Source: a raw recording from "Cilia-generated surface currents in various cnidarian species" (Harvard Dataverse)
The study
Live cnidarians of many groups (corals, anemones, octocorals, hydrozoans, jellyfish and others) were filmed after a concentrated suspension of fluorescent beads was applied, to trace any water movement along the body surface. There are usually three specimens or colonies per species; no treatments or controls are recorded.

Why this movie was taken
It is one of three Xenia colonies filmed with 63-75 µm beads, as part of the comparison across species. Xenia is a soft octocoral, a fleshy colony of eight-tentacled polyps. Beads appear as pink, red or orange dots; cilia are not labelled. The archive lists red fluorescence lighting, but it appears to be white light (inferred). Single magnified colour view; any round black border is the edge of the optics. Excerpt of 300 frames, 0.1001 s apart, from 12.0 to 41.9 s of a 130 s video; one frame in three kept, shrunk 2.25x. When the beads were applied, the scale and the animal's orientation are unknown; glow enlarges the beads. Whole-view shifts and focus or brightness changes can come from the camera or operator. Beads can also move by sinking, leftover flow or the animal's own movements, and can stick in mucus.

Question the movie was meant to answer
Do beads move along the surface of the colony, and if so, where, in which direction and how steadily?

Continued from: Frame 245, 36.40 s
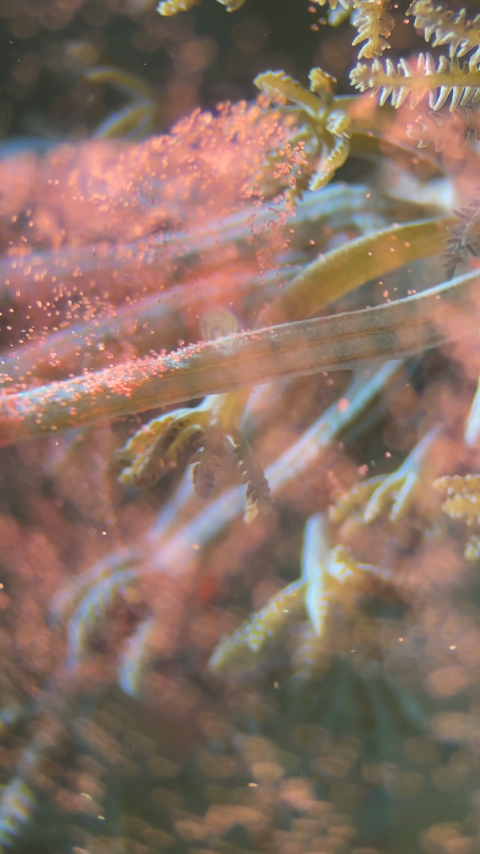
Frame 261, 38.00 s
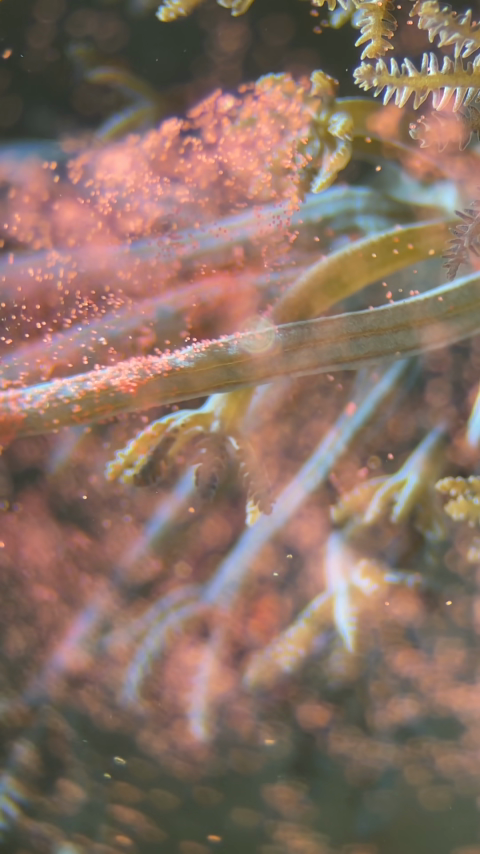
The lower polyps sway as whole units while the upper crowns barely move. The lower-left polyp's stalk swings steeper and faster than before, carrying its crown downward and toward the colony's middle, and the central lower polyp shifts the same way with its tentacles still extended. The motion is smooth and slow compared with a fold, so passive bending of soft stalks in flow is plausible, though slow stalk muscle could also act. The large crown's visible tentacles stay spread over 5 s after its fifth fold began, longer than any earlier interval.

The bead on the swaying stalk shifts with the tissue, strengthening the case for attachment. Two pale particles near the central crown rise steadily as it descends, so local water movement differs from the crown's, perhaps at another depth. The upper band covers more of the small crown, which stays open. The blurred disc slides in front of the foreground stalk past fixed crusted beads, so no ciliary stream is evident.

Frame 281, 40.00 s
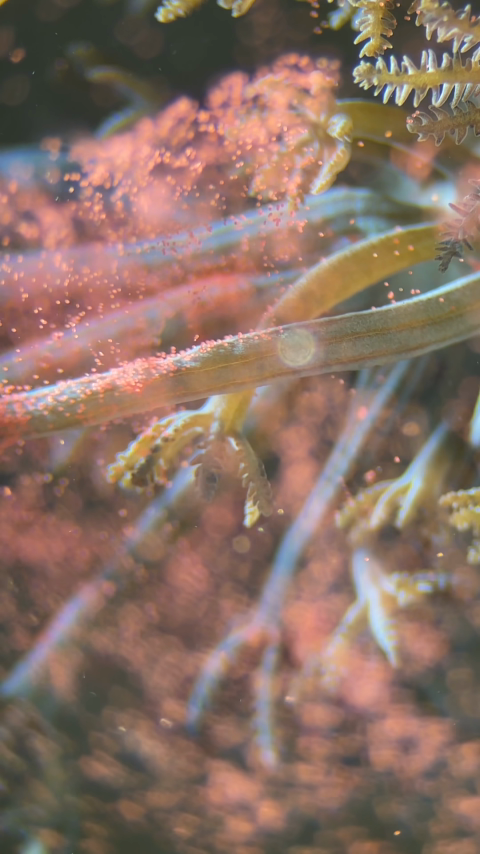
The large crown makes its sixth fold about 5.8 s after the fifth began, against 3.1–4.3 s before, so this pause was the longest yet. Its tentacles begin bending at 38.1 s, are most gathered near 38.6 s, return by 39.3 s and are nearly fully spread by 39.7 s. The stroke is still quick, so the open pause is what has lengthened; why the polyp waited longer cannot be told here. The lower polyp seen folding at 31 s folds again from 38.4 s and is out again by about 39.5 s, close to the large crown this time; its previous fold preceded the large crown's by over a second, so a shared trigger is not shown.

The lower-left polyp keeps swinging down and toward the colony's middle, slowing after about 39.3 s. Blurred bead clumps spread into the water below in a similar direction, which strengthens passive bending by flow over stalk muscle. A pale particle nevertheless rises steadily, so the flow is not uniform across depths.

The upper band covers still more of the small crown, advancing without visible reversal during the fold. Crusted beads on the foreground stalk stay fixed while the blurred disc slides by, so ciliary carriage remains unshown.

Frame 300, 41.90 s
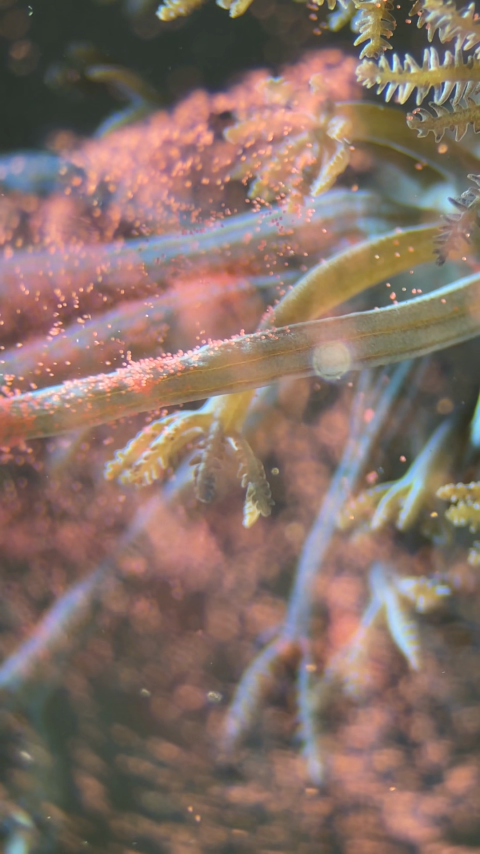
The large crown folds again, a seventh time, only about 2.3 s after the sixth began. Its visible tentacles start converging at about 40.4 s, are most gathered near 41.0 s, and are spread again by 41.6 s. A long pause followed by a short one means the rhythm has become more irregular rather than simply slower, widening the spread already present in its earlier intervals. The stroke itself remains quick, so what varies is probably when the tentacle muscle is triggered.

The lower-left polyp continues swinging smoothly toward the colony's middle, without pausing or reversing with this fold. Its neighbour shifts the same way by less, which still favours passive bending in flow. Bead clumps in the water below still travel briskly downward, so this current has not died away.

The blurred disc reaches the foreground stalk's lower edge, so it crosses the stalk rather than running parallel to it as I described earlier; crusted beads there stay put relative to the tissue. The upper band pushes slightly farther over the open small crown. Beads therefore rest on tissue or follow background flow, and no ciliary transport has been demonstrated in this excerpt.

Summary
This Xenia colony combines two kinds of movement: crowns folded quickly, probably by tentacle muscle with elastic mesoglea aiding reopening, while slower water currents moved most of the beads. Suspension was still being injected at 12.0 s. The tip left by about 13.5 s, and the foreground stalk had recovered from its bend by 13.7 s without the colony withdrawing. Polyps pulsed from the start on nearly still stalks. The uppermost crown was tightest near 13.3, 17.2, 21.6 and 25.2 s, then stayed open until it left view at about 29.8 s. The hanging crown began folds at 15.7, 18.8, 22.0, 24.8 and 27.5 s, about every 3 s. The large crown was most gathered near 17.7, 21.3, 25.4, 28.5, 32.9, 38.6 and 41.0 s; its intervals were 3.1–4.3 s, then 5.8 and 2.3 s. A lower polyp folded near 21, 31 and 38.5 s, and the small crown was not seen to fold. The bead scrolls loosened, an upper band spread over the small crown, and lower clumps drifted away. From about 33 s, a lower polyp swung toward the colony's middle, while beads crusting the foreground stalk stayed in place.

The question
Partly answered. Beads moved through the water around the colony, but I saw no sustained, directed stream along its surface. The upper band advanced unevenly toward and over the small crown (22.60, 34.70 and 41.90 s). Lower clumps moved outward and downward without reversing during folds. Residual injection flow probably explains the early motion, since beads far above the stalks slowed about fivefold between 14 and 25 s. It does not readily explain the lower stream: clumps there sped up between 16 and 22 s, and after 31 s moved at least as fast, allowing for the enlarged view. Pumping by the crowns, flow in the tank and sinking remain candidates; isolated Xenia polyps do keep up a nearly steady jet while pulsing (PMC12377810). Beads on the foreground stalk kept their order, shifting only slightly and together with pale patches of the tissue, while a blurred disc crossed in front roughly ten times faster (30.10, 34.70 and 41.90 s). This argues against rapid carriage there, but not against slow ciliary flow, flow beneath mucus or transport of smaller particles. Surface transport on tentacles and around mouths was not resolved.

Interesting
1. Polyps pulsed separately and at different rates, lining up only briefly (three crowns within 0.2 s near 24.8 s), and the large crown's intervals varied from 2.3 to 5.8 s while its stroke stayed quick. This could mean local pacemakers with variable triggering. The separate timing and the irregularity are clear; the mechanism is unknown. Longer whole-crown recordings, before and after beads and with neighbouring polyps separated, would test it.

2. Beads persisted along the upper side of the foreground stalk. They may be settled by gravity or held in mucus, perhaps with little clearance there. Their persistence is clear; adhesion is only moderately likely. Mucus staining, gentle rinsing, an inverted stalk and longer tracking could separate these explanations.

3. One lower polyp swung far toward the colony's middle while the upper stalks hardly moved, in water where bead clumps were moving briskly in a similar direction. Flow could bend a compliant stalk, or stalk muscle could act locally. The swing is clear, its cause uncertain. Filming in still water, with and without a muscle relaxant, while tracking nearby particles in three dimensions would help decide.

